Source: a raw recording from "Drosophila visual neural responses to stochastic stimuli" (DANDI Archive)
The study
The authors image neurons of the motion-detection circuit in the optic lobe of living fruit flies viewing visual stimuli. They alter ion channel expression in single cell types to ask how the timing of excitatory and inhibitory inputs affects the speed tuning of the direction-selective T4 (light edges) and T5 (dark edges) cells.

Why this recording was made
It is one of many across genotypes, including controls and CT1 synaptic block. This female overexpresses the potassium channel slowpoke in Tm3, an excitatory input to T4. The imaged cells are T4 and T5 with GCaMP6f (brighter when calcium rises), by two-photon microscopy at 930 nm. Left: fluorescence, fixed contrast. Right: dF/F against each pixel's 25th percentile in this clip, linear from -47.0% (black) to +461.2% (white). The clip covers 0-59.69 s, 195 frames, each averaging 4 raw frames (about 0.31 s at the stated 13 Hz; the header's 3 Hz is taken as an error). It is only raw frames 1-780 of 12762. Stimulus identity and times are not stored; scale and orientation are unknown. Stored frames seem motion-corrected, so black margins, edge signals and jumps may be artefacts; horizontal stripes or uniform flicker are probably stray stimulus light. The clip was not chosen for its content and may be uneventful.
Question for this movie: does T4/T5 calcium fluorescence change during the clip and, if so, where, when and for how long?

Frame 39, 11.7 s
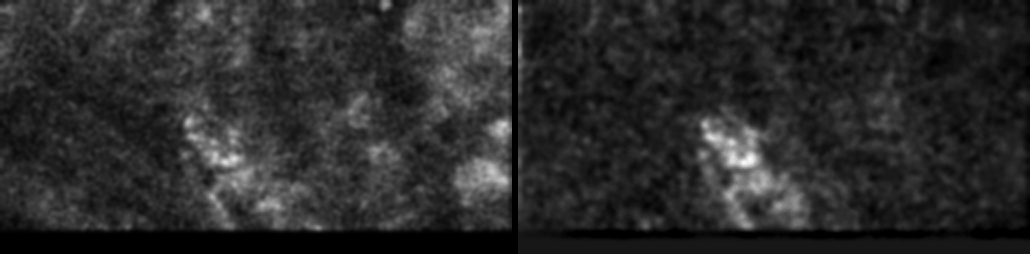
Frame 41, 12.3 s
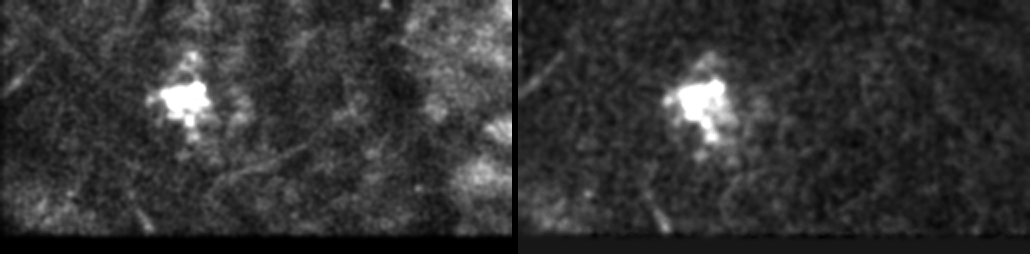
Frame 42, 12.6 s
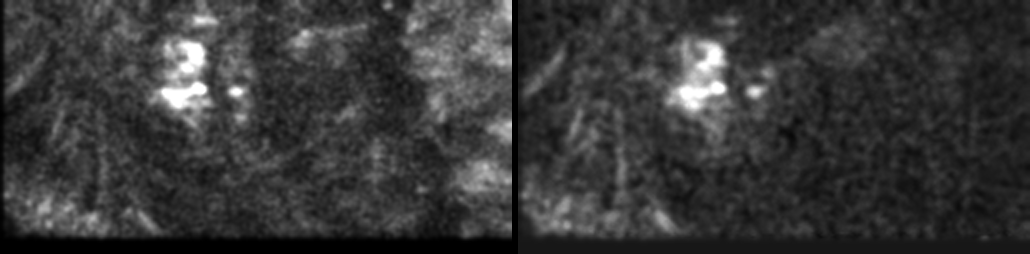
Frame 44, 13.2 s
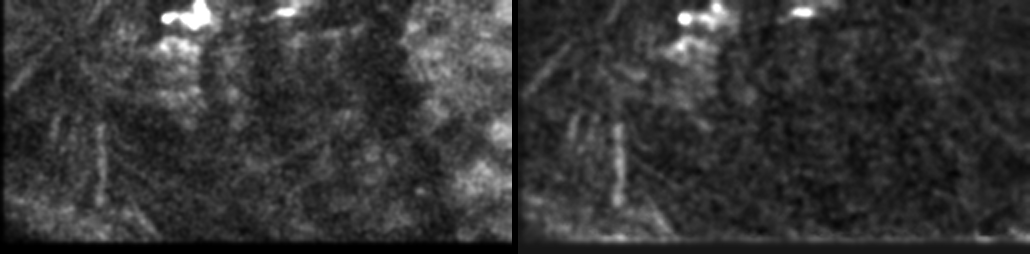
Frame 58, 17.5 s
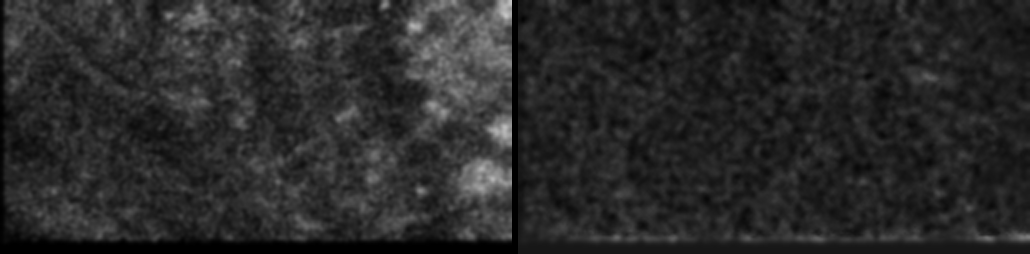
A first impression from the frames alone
The stripes may be successive lobula plate layers, with opposite directions driving the two nearest the fibres. Seen: raw fluorescence shows roughly parallel bright stripes separated by darker gaps. Waves 1 and 2 finish mainly in the stripe nearest the fibres. The inward parts of waves 3 and 4 follow the next stripe. Stripes farther away respond only weakly. The bright rounded bodies and dense tissue beyond them barely respond. Known: T4/T5 axons enter the lobula plate from the inner chiasm side, the four layers are stacked by preferred direction, and T4/T5 somata lie in the cortex behind the plate. Inference: the order here may be fibres, layer 1, layer 2, weakly driven layers 3 and 4, then somata. The waves would then be front-to-back and back-to-front motion, and the 'dense neuropil' of the notes may be partly cell-body cortex, which would explain its weak response. The background does not give this orientation.

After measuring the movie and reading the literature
Two neighbouring brain layers prefer opposite motion directions
Two thin neighbouring bands of motion-detecting nerve endings in the fly brain light up more strongly for opposite directions of a travelling wave of activity, which fits the known layered map of motion direction in the lobula plate, probably its layers 1 and 2.

T4 and T5 cells send axons to the lobula plate, where four stacked layers each carry one motion direction. The first reader proposed that the stripes here are those layers, the two nearest the fibres being driven in opposite directions, and that the bright far tissue is partly cell bodies.

What could not be tested comes first. There is no stimulus log, vertical motion, stack or subtype driver, so layer numbers, front-to-back labels and cell-body identity remain inferred.

The opposed pair is real in this movie. Four of four complete waves fit it: the first two run up the image mainly in the fibre-side stripe, the next two down it mainly in the second (rank correlation of peak time with row -0.97, -0.85, +0.97, +0.95). Linear, stray-light-subtracted peaks are 3.26, 1.50, 0.66, 0.50 dF/F in stripe 1 and 0.70, 0.21, 2.15, 1.39 in stripe 2. A border placed with one wave pair and tested with the other separates opposite signs in 18 of 21 rows one way and 19 of 19 the other, and index agreement beats a spatial-shift null (p = 0.002). The cut-off fifth wave, unused in these tests, again favours the fibre side, 456 against 218.

The pair appears in three of five other movies, one a control. It does not appear in two: one drifts and shows a single preference, the other hardly responds. In the control the order is reversed in a mirrored-looking layout, which argues against presentation order; an opposite eye is only a guess. Background light steps suggest alternating light and dark edges, so stripes would sort direction rather than polarity.

Against the reading: the third stripe's top reaches 1.62 dF/F, so it is not simply weak; the top of stripe 1 answers all four waves; three border rows fail. I lowered layers 3/4 to 60% and layers 1/2 to 80%. Far tissue does respond weakly (0.08-0.26) and contains round bodies, some with dark centres, as expected of cortex.

Could processing produce this? Four-frame averaging blurs time by 0.3 s but cannot reverse a spatial preference; the baseline is shared by all waves; gamma and light leakage were removed; under 0.3% of active pixels were near saturation. The excerpt, 780 of 12762 raw frames, limits each direction-polarity condition to one complete pass.

The nearest opened paper, PMC8769539, already shows opposed neighbouring layers with known stimuli; the anatomy is in PMC5997761 and PMC6797552. The source paper could not be opened; its abstract does not mention this. Nothing new is established.

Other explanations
1. Stripes split T4 (ON) from T5 (OFF). For: fibres differ between E1/E3 and E2/E4. Against: each stripe answers one wave of each inferred polarity. 2%; rests on the inferred polarity.

2. Adaptation or presentation order. For: S1-preferred waves come first. Against: S2 is weak then strong, E5 returns to the fibre side, and control o4 has the reverse order. 1%.

3. Stray light or motion correction. For: additive light steps, edge artefacts. Against: local travelling signals up to 3.3 dF/F after subtraction; no shift explains a reversed preference across one border. 1%.

4. Active pair is layers 3 and 4 (vertical motion). For: stimulus axis unrecorded. Against: two dimmer stripes lie between them and the apparent somata, and the pair is on the fibre side. About 15%; untestable here.

5. Far tissue is synaptic neuropil. For: bright, mostly unresolved. Against: round bodies, weak responses. About 15%; no stack.

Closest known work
NEAREST: PMC8769539 (opened at passages): GCaMP6f in T4/T5 terminals, ON and OFF edges in eight directions; layers A/B average front-to-back and back-to-front, C/D up and down. Same: opposite tuning in neighbouring layers. Differs: known stimuli, 14 flies, tuning gradients within layers A and B. Left as new: nothing established; only that this raw clip shows it.

PMC5047565 (opened): GCaMP5 in T4/T5 terminals, separate sublayers for four directions. Same: functional layer map. Differs: gratings of known direction.

PMC5997761 (opened at passages): layers 1-4 represent front-to-back, back-to-front, up, down. Same: layer assignment. Differs: developmental study.

PMC6797552 (opened at passages): T4 somata in lobula plate cortex, cell-body fibres through all strata, bundles in the second chiasm. Same: the fibres-layers-somata order. Differs: EM, no activity.

PMC5582866 (abstract only): direction tuning of all T4/T5 subtypes.

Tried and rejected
- Correlation of the two direction indices over a wide mask in the main movie: only 0.43, since it includes fibres and other tissue; 0.72 within the active stripes.
- First border test used all waves both to find and to test it, which is circular; redone with separate wave pairs.
- My first version of this report quoted only rows 70-200 and misquoted the smallest fibre-side index as -0.27; it is -0.21, and all 22 rows are now reported.
- dF/F had been taken from gamma-compressed pixels; redone linear; conclusions unchanged.
- Without stray-light subtraction dense tissue seems to reach 0.29.
- o3 index correlation 0.41 is above its null, but within one preference, so it is not counted as a repeat.
- Linear wave fits in o5 uninformative: its bands run nearly horizontally.

